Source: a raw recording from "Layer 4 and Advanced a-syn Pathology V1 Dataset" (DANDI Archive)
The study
Alpha-synuclein preformed fibrils, which seed Lewy-like aggregates, were injected into mouse primary visual cortex (V1), and neuronal calcium was imaged there in vivo, in layer 4 at 3-6 months and in Thy1-jRGECO1a mice at an advanced stage, 11-13 months.

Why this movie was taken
It is one of many runs collected to follow neuronal activity at the advanced stage; it was not chosen for its content and may be uneventful. It is a spontaneous activity run in a live Thy1-jRGECO1a mouse 13 months after injection; the file does not say whether fibrils or control were injected. Two-photon imaging of jRGECO1a, a red calcium indicator in excitatory neurons that brightens when they fire; it does not label aggregates. Left: fluorescence, fixed contrast. Right: same field, dF/F against each pixel's 30th percentile in this clip, black 0% to white +80%; fine speckle is noise, embossed edges are tissue motion. Excerpt of raw frames 1502-2101 of 3005 (10 Hz), 4 averaged per frame: 150 frames, 0.4 s apart, 0 to 59.6 s. Frames were rigidly aligned (largest shift 5 px) and smoothed in time and space, so brief events are blurred. Scale not recorded; the picture may be rotated or mirrored.

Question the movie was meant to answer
Which cells or areas, if any, change in calcium signal without a presented stimulus, when, and how often?

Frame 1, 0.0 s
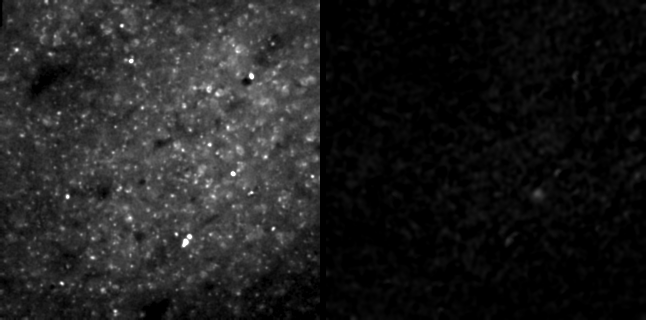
These are excitatory neurons of mouse visual cortex, packed in a mesh of dendrites and axons and fed by blood vessels, which probably account for the dark, unlabelled gaps. When such a neuron spikes, voltage-gated channels admit calcium, which binds jRGECO1a and brightens it; pumps and buffers then clear the calcium. In Thy1-jRGECO1a mice the signal halves within about 0.1-0.2 s of the last response peak (PMC6181368), so a short burst should fade within a second here and a longer signal implies continued calcium entry or slow clearance. With no stimulus presented, any activity comes from recurrent cortical circuits, thalamic input and changes in arousal. The run asks how often cells fire alone or together at 13 months, when seeded alpha-synuclein could have altered synapses and excitability, though this animal's treatment is unknown and aggregates are unlabelled.

At this moment the network is mostly quiet: dF/F stays near baseline, except in one compact, roughly soma-sized spot raised by about 20%, probably a neuron that has fired recently or is still firing. A smaller, elongated signal beside it could be a process or slight tissue movement. The many intense puncta in the raw fluorescence show no matching dF/F rise, so their brightness is not evidence of firing. Indicator accumulated in lysosomes, known in these mouse lines (PMC6181368), is a likely source, and lipofuscin, common in aged cortex, is another.

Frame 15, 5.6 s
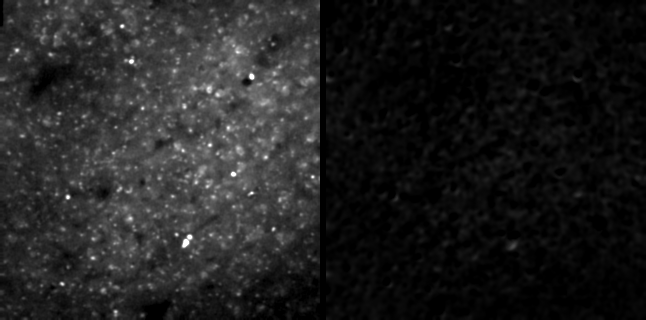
The one neuron that looked active has returned to baseline: its soma-sized dF/F spot is gone by 0.8 s and does not come back through 5.6 s. That fast loss fits the end of a short burst, with pumps and buffers clearing calcium and jRGECO1a releasing it, rather than sustained firing. Since the clip caught only the decay, the burst's onset and size are unknown. No other cell shows a clear transient in the sampled moments, and there is no synchronous population event, so spontaneous activity here is sparse, although single spikes could be lost in the noise.

The earlier elongated signal is better read as motion than as a process: it hugs the edge of a bright, stable punctum, as does another at the brightest cluster. By 5.6 s these edges have changed shape and faint embossing spans the field, so the brain has probably shifted slightly, perhaps with a body movement, rather than cells firing.

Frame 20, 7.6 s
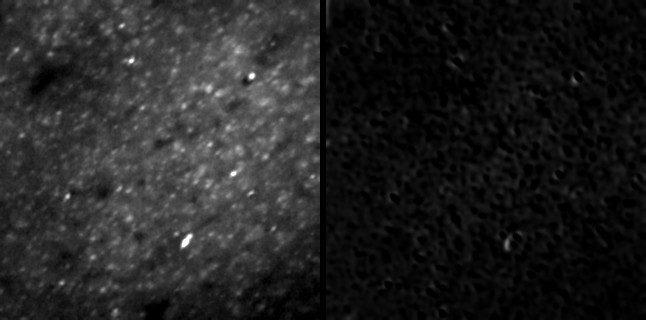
The brain itself moves at the end of this interval, with no clear sign that any neuron has fired. From 5.6 to 6.8 s the cortex stays quiet: no soma brightens and fades like the burst decay seen at the start. By 7.6 s somata and puncta across the field are smeared along one shared diagonal, and dF/F shows paired light and dark edges throughout. Calcium entry would instead fill individual cell bodies. The signal at the brightest cluster also stays at its edge, beside a dark rim, so displacement explains it better than firing.

The onset is fast, within about 0.4-0.8 s, and probably reflects a body movement such as a running step or grooming, though behaviour is not shown. In other mice, running strengthens V1 responses to visual stimuli, but in darkness only about 28% of layer 2/3 excitatory neurons responded to it, against 47% during gratings (PMC5030095). With no stimulus here, a modest response or none would not be surprising. None is visible yet, but this blur could hide small transients.

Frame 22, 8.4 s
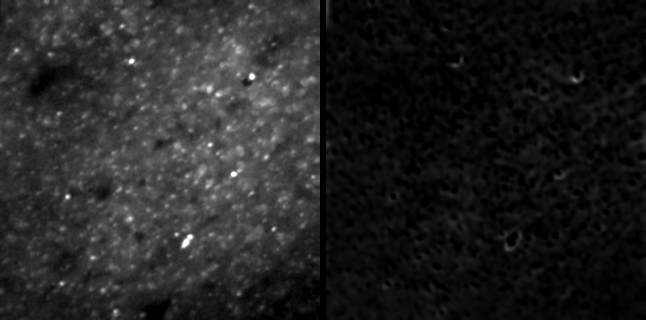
The brain is coming to rest after its movement, and still no neuron visibly joins in. The tissue stays smeared along the same diagonal at 8.0 s, then sharpens by 8.4 s, with the brightest cluster again resolving into separate puncta, so the strong movement lasted roughly a second. It has not fully returned to its resting position: several puncta now carry a dF/F crescent on the same side, and the brightest cluster has a rim around a dark centre. Calcium entry would raise the centre of a cell, so these rims fit a small residual displacement, possibly including a shift in depth, which rigid alignment in the plane cannot correct.

With the image sharper, the absence of soma-sized transients is better evidence than during the blur. Any arousal input accompanying the movement has not produced a visible population response so far, although weak firing or a slower response remains possible.

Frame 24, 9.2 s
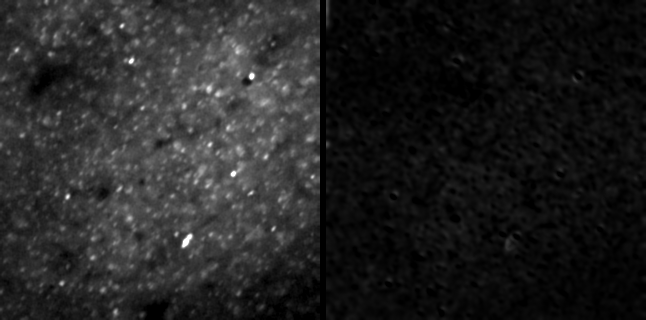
The cortex is still settling, and no neuron shows a clear calcium transient in the second or so after the strong movement. The crescents beside bright puncta weaken by 8.8 s, as expected if the tissue is drifting back toward its resting position. At 8.8 and 9.2 s the brightest cluster is again merged into one elongated shape, and faint diagonal texture remains in dF/F, so recovery is incomplete or interrupted by a much smaller shift. The cluster's dF/F now partly fills in, but with that same texture and beside a dark edge, so smearing explains it better than calcium entry.

The whole field, without any soma standing out, is about 2% brighter than just before the movement. This rise came with the movement and has held through 9.2 s, slightly stronger below the centre of the field. Weak, shared calcium entry in dendrites and axons, such as arousal might drive, could do this. Because blur persists too, a small change in depth is an equally good explanation.

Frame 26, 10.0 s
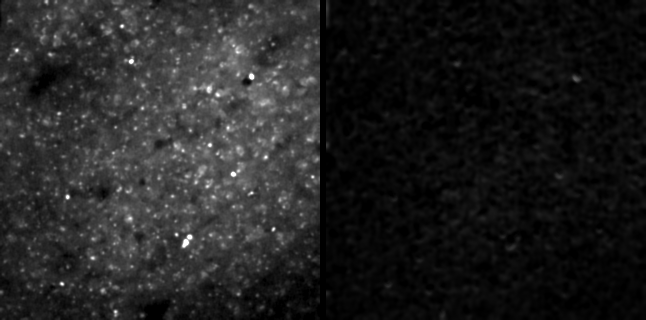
The brain has come almost back to rest, and no individual neuron stands out about two seconds after the strong movement. The diagonal texture fades by 9.6 s, and at 10.0 s the brightest cluster again separates into distinct puncta and the whole tissue looks sharp, so the shift has largely ended. The one spot that stands out in dF/F lies against the bright punctum beside a dark gap, probably a vessel. It was a rim at 9.2 s and shrinks to a small spot rather than filling a soma, so slight residual displacement explains it better than firing.

The faint, field-wide rise is fading slowly rather than vanishing: it is about 2.5% at 10.0 s, against just over 3% at 9.2 s, although the tissue is already sharp. It also remains weaker over the large vessel than over neuropil. Both fit a small, arousal-driven calcium rise in dendrites and axons. A lingering depth offset or a change in blood absorption could still produce it, so the cause is open.

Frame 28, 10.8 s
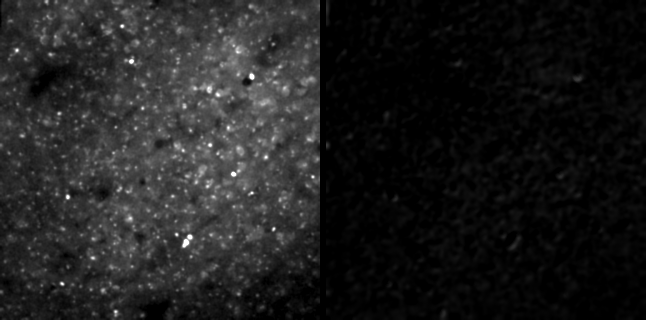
No neuron shows a soma-sized transient from 10.0 to 10.8 s, roughly two to three seconds after the strong movement, as the brain settles. The tissue remains sharp, and the few small dF/F spots keep their places as thin crescents beside bright puncta. This steadiness fits a small leftover displacement better than firing, since a brief burst should fade over this time.

The only broader change is that the faint, field-wide brightness falls from about 2.5% to below 1%, close to its level before the movement. The background is lowest above and to the left of the field's centre. Because the fall is gradual, spans the whole field and follows the return of focus, weak neuropil calcium could be clearing, but a small depth drift or more blood absorbing light could also cause it. The change is too small to count as a network event.

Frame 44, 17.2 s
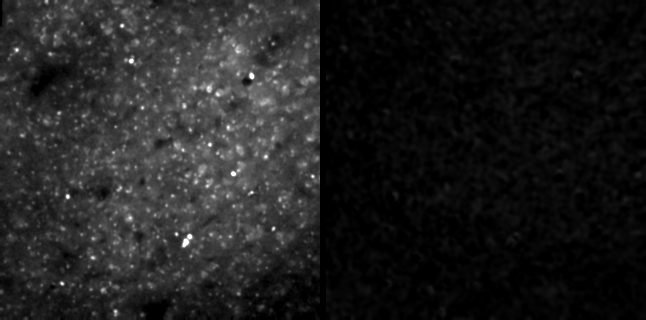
The brain makes a slower, smaller shift and then settles, while no neuron shows a clear calcium transient in the sampled moments. Bright puncta already carry small dF/F spots at 12.0 and 12.8 s; by 14.0 s the whole tissue shows parallel diagonal texture, which persists at 15.2 s, weakens by 16.0 s and is almost gone at 17.2 s. The brightest cluster partly fills in, as a firing cell might, but it rises and fades with this texture and with other puncta, so shared displacement explains it better. Lasting at least a second without strong blur, this looks more like a held offset, perhaps from a posture change, than the earlier jolt.

As the tissue settles, the low background above and to the left of centre recovers to near baseline. This weakens my earlier suggestion of clearing neuropil calcium and favours a small position or depth change. Spontaneous firing still appears sparse, though brief or weak events may be missed.

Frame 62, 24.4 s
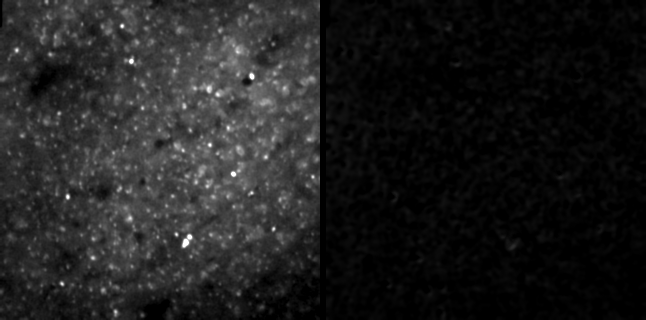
The neurons stay near baseline and the brain makes only small, reversible shifts. No cell body brightens and then fades in the moments sampled. At 18.4, 20.8 and 23.2 s, dF/F shows faint texture across the tissue, with small crescents beside bright puncta, but at 19.6, 22.0 and 24.4 s most of it is gone. The crescents at 20.8 and 23.2 s recur beside the same puncta with the same orientation, whereas those at 18.4 s are oriented differently. Repeated displacement toward a similar position explains this better than several neurons firing together twice. Small posture changes or breathing are possible causes, and imperfect alignment could contribute; the sampling is too sparse to establish a rhythm.

The raw tissue stays sharp, so the absence of clear, soma-sized transients is reasonably informative. So far, the decay at the start remains the only probable firing event. Such sparse activity cannot by itself be attributed to synuclein pathology, since treatment is unknown and dim or brief responses may be missed.

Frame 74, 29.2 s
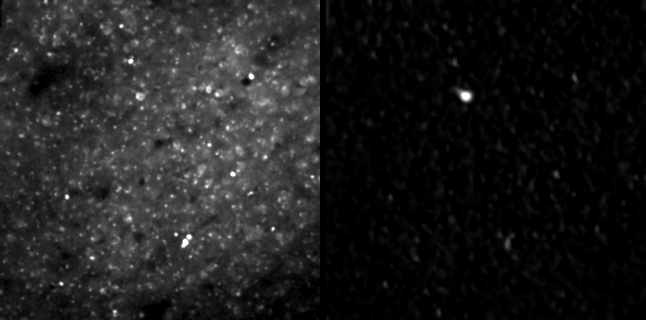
One neuron fires strongly on its own while its neighbours stay near baseline, the clearest event so far. Calcium is at baseline in this cell at 26.0 s, modestly raised by 26.8 s and above the +80% display limit from 27.6 through 29.2 s. The same soma brightens in the raw fluorescence as a bright ring of cytoplasm around a darker, nucleus-like core, so motion cannot explain it. Strong motion texture at 29.2 s appears only after the rise.

A short tail extends from the soma throughout, probably a proximal dendrite, where back-propagating spikes open calcium channels in other cortical neurons; an overlapping process is possible. The raw signal climbs over about 1.5 s to roughly +125% at 28.0 s, as if several spikes or bursts add up, then eases to about +110% by 29.2 s. Because the tissue shifts during that dip, it may not be real decay. Lasting at least 1.6 s above the limit, the elevation suggests repeated firing, since calcium from one short burst should clear sooner. No neighbouring cell joins in, so this is not a population event, and one active cell says little about synuclein-related hyperexcitability.

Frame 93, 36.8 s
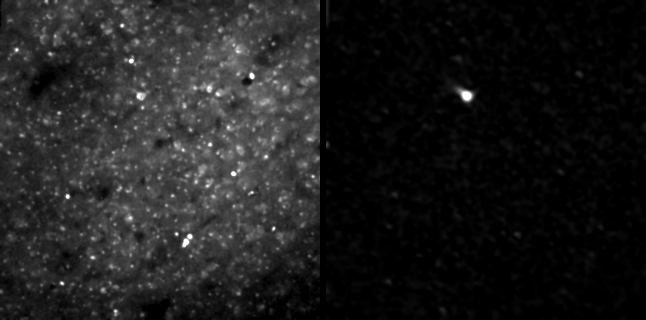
The same neuron holds its calcium high rather than recovering: its soma stays above the +80% limit at every sampled moment from 29.2 to 36.8 s, extending the elevation to at least about nine seconds. The raw signal even climbs, from roughly +110% near 29.6 s to about +145% at 34.0 s, above its first peak, and is similar at 36.8 s. A single burst that clears slowly could only fall, so calcium entry is probably being renewed, by continued spiking or a sustained depolarisation. Plateau potentials with persistent firing occur in rat layer 2/3 pyramidal cells under cholinergic modulation in slices (PMC11630621). No separate bursts are resolved, only slow undulations. A failure of calcium control is possible too, but the nucleus-like core stays darker than the cytoplasm, unlike the nuclear filling taken as a sign of sick cells (PMC6181368). The tail also strengthens, supporting entry into a probable proximal dendrite.

The motion texture is largely gone by 30.4 s while the cell's signal remains, further excluding displacement as its cause. No neighbouring soma joins in, so even this long activity recruits no visible local response, although weak synaptic effects below spike threshold would be missed.

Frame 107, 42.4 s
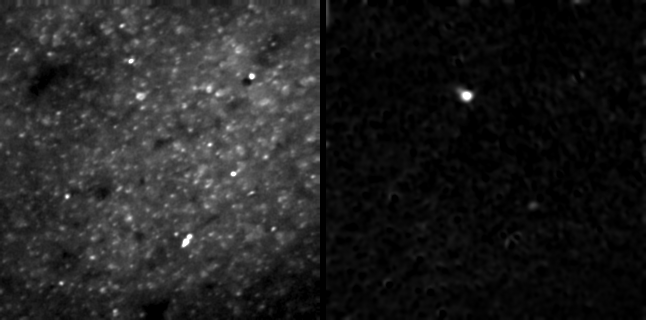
The same neuron still holds its calcium high: its soma stays above the display limit at every sampled moment, extending the elevation to about 15 s. Its raw signal stays between about +130% and +140% to 42.0 s, so continued spiking or repeated entry remains the likeliest explanation, with poor calcium clearance as the alternative. Soma and tail both dim slightly at 42.4 s, but the tissue blurs at the same moment, so this is not yet evidence of recovery.

From 41.6 s the brain shifts again: crescents appear beside bright puncta, then become dark-centred rims as the tissue smears diagonally at 42.4 s. One compact spot to the other side of the field's centre behaves differently and is probably a second neuron, or a dendrite cut across, firing briefly. It is absent at 40.4 s, rises at 41.6 s, peaks at about +25% at 42.0 s and is already falling at 42.4 s, filled and in place throughout. At 41.6 and 42.0 s the tissue is still fairly sharp and no other bright structure in the field brightens comparably. A depth shift would be expected to carry more than one of them into focus, though it is not excluded. The spot is smaller than the active soma, so whether it is a cell body is uncertain.

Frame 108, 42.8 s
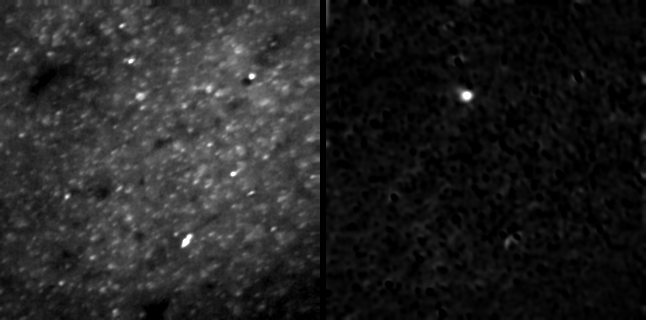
The second, briefly active cell or process has lost most of its signal: its compact spot drops from about +17% to +10% within 0.4 s, after peaking near +25% at 42.0 s. It rose before the tissue was strongly displaced and is fading while the displacement grows, so its time course does not follow the movement. A short burst fits well, since jRGECO1a can lose much of a small transient in this time. A structure carried briefly into and out of focus remains possible.

The displacement has spread. Dark pits with faint rims now cover most of the field, and the brightest cluster merges into one elongated shape, as when small bright structures leave their resting positions, perhaps partly in depth.

The persistently active neuron is the exception: its soma stays filled and above the display limit. Its tail keeps about the same strength as at 42.4 s, so dendritic calcium shows no clear fall. No other soma joins in.

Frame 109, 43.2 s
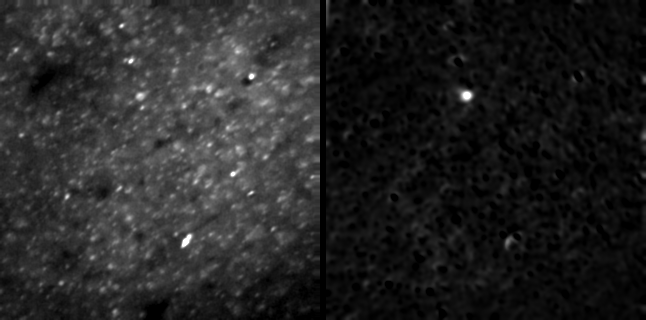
The same neuron keeps its calcium high while the brain holds its displaced position. Its soma stays filled and above the display limit, so the elevation has now lasted about 16 s, still best explained by renewed spiking, with slow calcium clearance as the alternative. The tail is now little more than a shoulder on the soma, but its own signal is about as strong as at 42.4 s; its outline is smeared and the surrounding tissue is brighter. Loss of contrast or focus therefore explains its shorter look better than calcium clearing from the probable dendrite.

The shift has deepened slightly: dark pits keep their places but are more distinct, and the crescent at the brightest cluster strengthens. Many pits lack an equally bright partner edge, and the whole field is about 4% brighter than its baseline, which suggests that part of the movement is in depth.

The second cell or process no longer stands out, although the displacement is now greater than when it was bright. That favours a brief burst over a passing focus change, without proving it. No other soma joins in.

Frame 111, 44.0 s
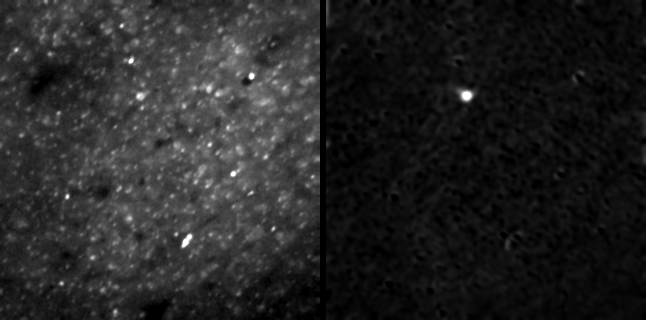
The brain moves back toward its resting position, and the persistently active neuron comes through with its calcium still high. Pits and rims across the field change little at 43.6 s, then mostly fade by 44.0 s as the raw puncta sharpen and the brightest cluster separates again. Thin crescents remain beside a few bright puncta, so a small offset persists.

The neuron's soma stays above the display limit, extending its elevation to more than 16 s, with renewed spiking still likelier than slow clearance. As the tissue sharpens, its raw signal recovers from about +115% to +130%, so the dip during displacement was mainly optical. Short, tapered signals reappear at the soma's edge, on the side of the earlier tail and more faintly on another side, as if processes had moved partly out of focus, although fresh calcium entry could also restore them.

The second, briefly active cell or process does not brighten again as focus returns, which fits a short burst. No other soma joins in, so the sustained activity is still confined to one cell.

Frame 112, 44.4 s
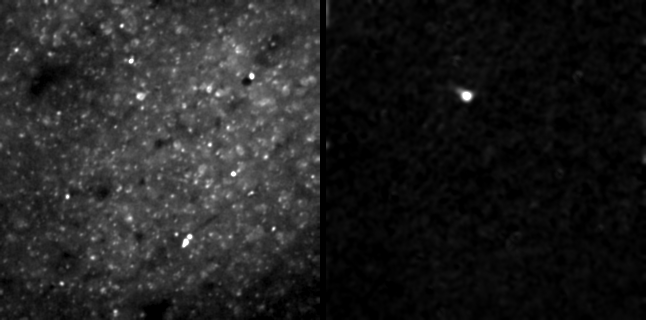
The brain is now almost back at its resting position, and the same neuron is still loaded with calcium, about 17 s after it first passed the display limit. The dark pits across the tissue are gone by 44.4 s, and the crescents beside the brightest cluster and another punctum fade to traces.

As focus returns, the tail on its original side becomes longer and clearer, while the fainter signal on the soma's other side weakens. The first process therefore probably kept its calcium throughout and had slipped out of focus, so its shorter look from 42.4 to 43.2 s should not be read as dendritic recovery. The second signal may be another thin process seen at a slightly different depth. The soma's raw signal, about +130%, matches its level before the shift. A high level in both soma and probable dendrite fits continued spiking, though slow clearance is not excluded.

With the tissue steady, neighbouring somata remain near baseline, so the sustained activity is still confined to one cell.

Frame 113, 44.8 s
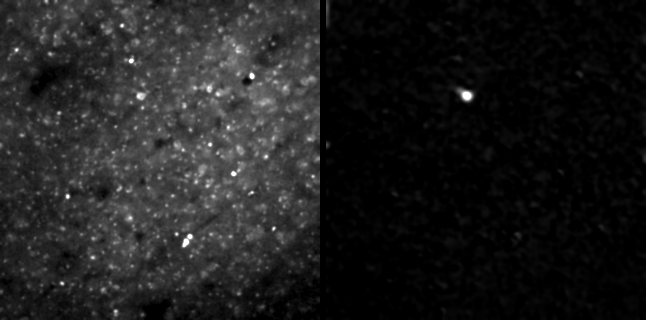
The same neuron keeps its calcium high with the tissue nearly at rest: its soma stays above the display limit, about 17 s after first passing it, and the tail keeps nearly the same length and strength. The raw signal of the soma is steady too, at about +130%. This steadiness supports the view that the tail's earlier shrinkage was a loss of focus. Stable calcium in soma and probable dendrite favours continued entry through spiking, but 0.4 s is too short to exclude slow clearance.

Around it, background dF/F falls across most of the field, leaving sparse, noise-level texture and no new soma-sized transient. The whole field had brightened by about 5% at 43.6 s, and it is now back near its level before the movement. The rise and fall track the displacement closely and include dark vessels, so a change in depth is the simplest cause. Extra blood absorbing light, or a small neuropil calcium change, could also contribute. It is not a network event.

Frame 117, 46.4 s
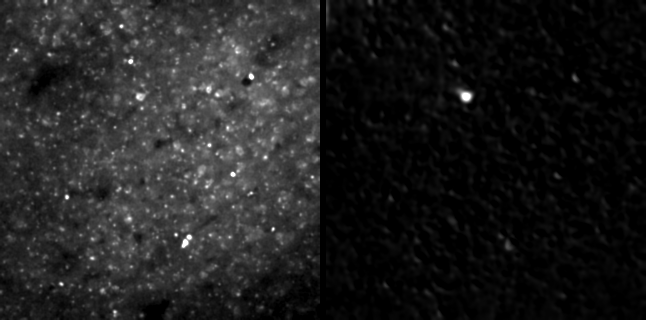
The same neuron keeps its calcium high while the brain begins another small shift. Its soma stays filled and above the display limit throughout, so the elevation has now lasted about 19 s. Renewed spiking remains likelier than slow clearance. The raw signal of the soma eases from about +135% at 45.2 s to +120% at 46.4 s, without separate bursts. The tail is steady to 45.6 s, then slightly shorter and blunter at 46.0 and 46.4 s. Because both changes come with the shift, they are not good evidence that calcium is falling.

The shift builds gradually: the tissue is quiet at 45.2 s, faintly textured at 45.6 s and clearly streaked by 46.4 s. Small dF/F spots strengthen together on the same side of several bright puncta, including the brightest cluster and one near the active neuron. Displacement explains that shared direction better than several cells firing at once. The raw tissue stays fairly sharp, so the movement is slight, and no other soma convincingly joins in.

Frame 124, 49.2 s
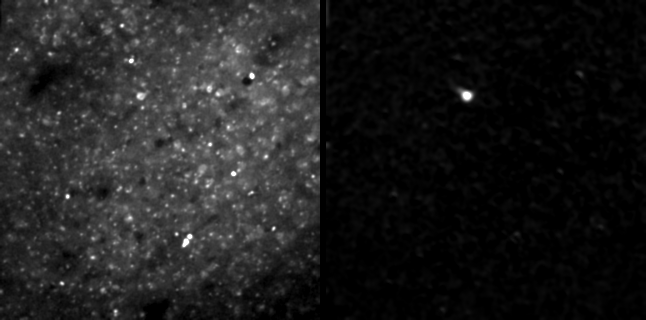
The brain holds its small displacement for about two seconds, then returns to rest within about 0.8 s, while the same neuron keeps its calcium high. The diagonal texture and the spots beside bright puncta barely change from 46.4 to 48.4 s, weaken together at 48.8 s and are almost gone by 49.2 s. That shared, step-like release confirms displacement rather than firing at the brightest cluster, and fits a held posture better than breathing, though behaviour is not shown.

The active soma stays above the display limit, extending its elevation to nearly 22 s. Its raw signal sits near +120% during the hold and rises to nearly +130% as the tissue settles, so the preceding dip was mostly an effect of position. The tail looks longer and thinner again at 49.2 s, but its signal close to the soma is somewhat weaker than at 45-46 s, even with the tissue settled. Calcium in the probable dendrite may therefore be starting to fall, although focus affects so thin a process strongly. With the background now very quiet, no neighbouring soma has joined in.

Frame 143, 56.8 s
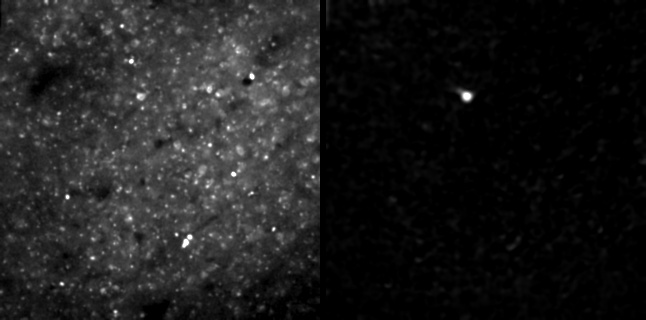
The same neuron keeps its calcium high for the whole interval but is probably starting to decline. Its soma stays above the display limit at every sampled moment, so the elevation has lasted about 29 s. The raw signal holds near +130% to about 52.5 s, then eases to about +115% by 56.8 s, and the clipped area shrinks with it. The probable dendrite is still raised, but only by about 12%, against roughly 20% at its strongest. A load cleared at jRGECO1a's usual pace would have gone long ago, so ongoing but weakening entry is more likely, through continued spiking or a lasting failure of calcium control in a stressed or damaged cell; very slow clearance now fits too. The nucleus-like core stays darker than the cytoplasm, which argues mildly against damage, but this recording cannot settle it.

The brain makes only slight shifts, so position may account for part of the decline. Faint texture appears from 50.4 to 52.8 s, and again with a different orientation at 55.6 s, when the tail looks bent. A second small arm shows on the soma's other side for much of the interval and weakens by 56.8 s; a faint process lies there in the raw fluorescence. A faint spot near the active neuron lies at a bright punctum and follows the texture, so it is probably motion. No other soma joins in.

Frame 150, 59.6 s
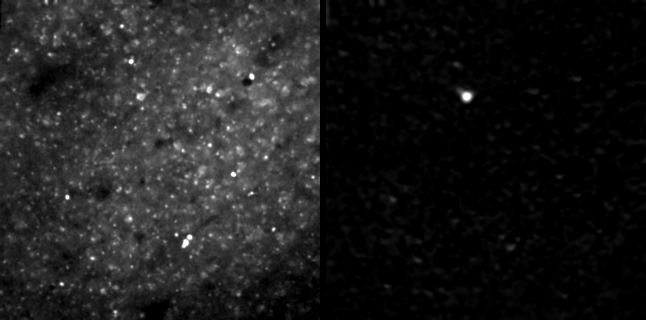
The same neuron ends the clip still loaded with calcium: its soma stays above the display limit through 59.6 s, about 32 s after first passing it. Its raw signal is nearly level at about +110% to +115%, roughly a quarter below its maximum, and the probable dendrite stands at about half its strongest signal. Recovery is therefore slow and partial. Weakening entry, through continued spiking or failing calcium control, remains the best explanation, with very slow clearance possible and small shifts contributing. Because this cell was quiet for the first 26 s, its baseline is sound and the rise is a real change of state. A neuron active throughout would set its own high baseline and be missed.

The brain makes one more slight shift by 58.4 s: crescents at several bright puncta move together to a new edge and stay there. A faint spot near the active neuron strengthens with them, so it is probably motion.

Over this minute, then, spontaneous activity is one prolonged event, one probable burst ending at the start and one further probable brief burst at 42 s, with no clear population event. Treatment being unknown, none can be tied to synuclein.

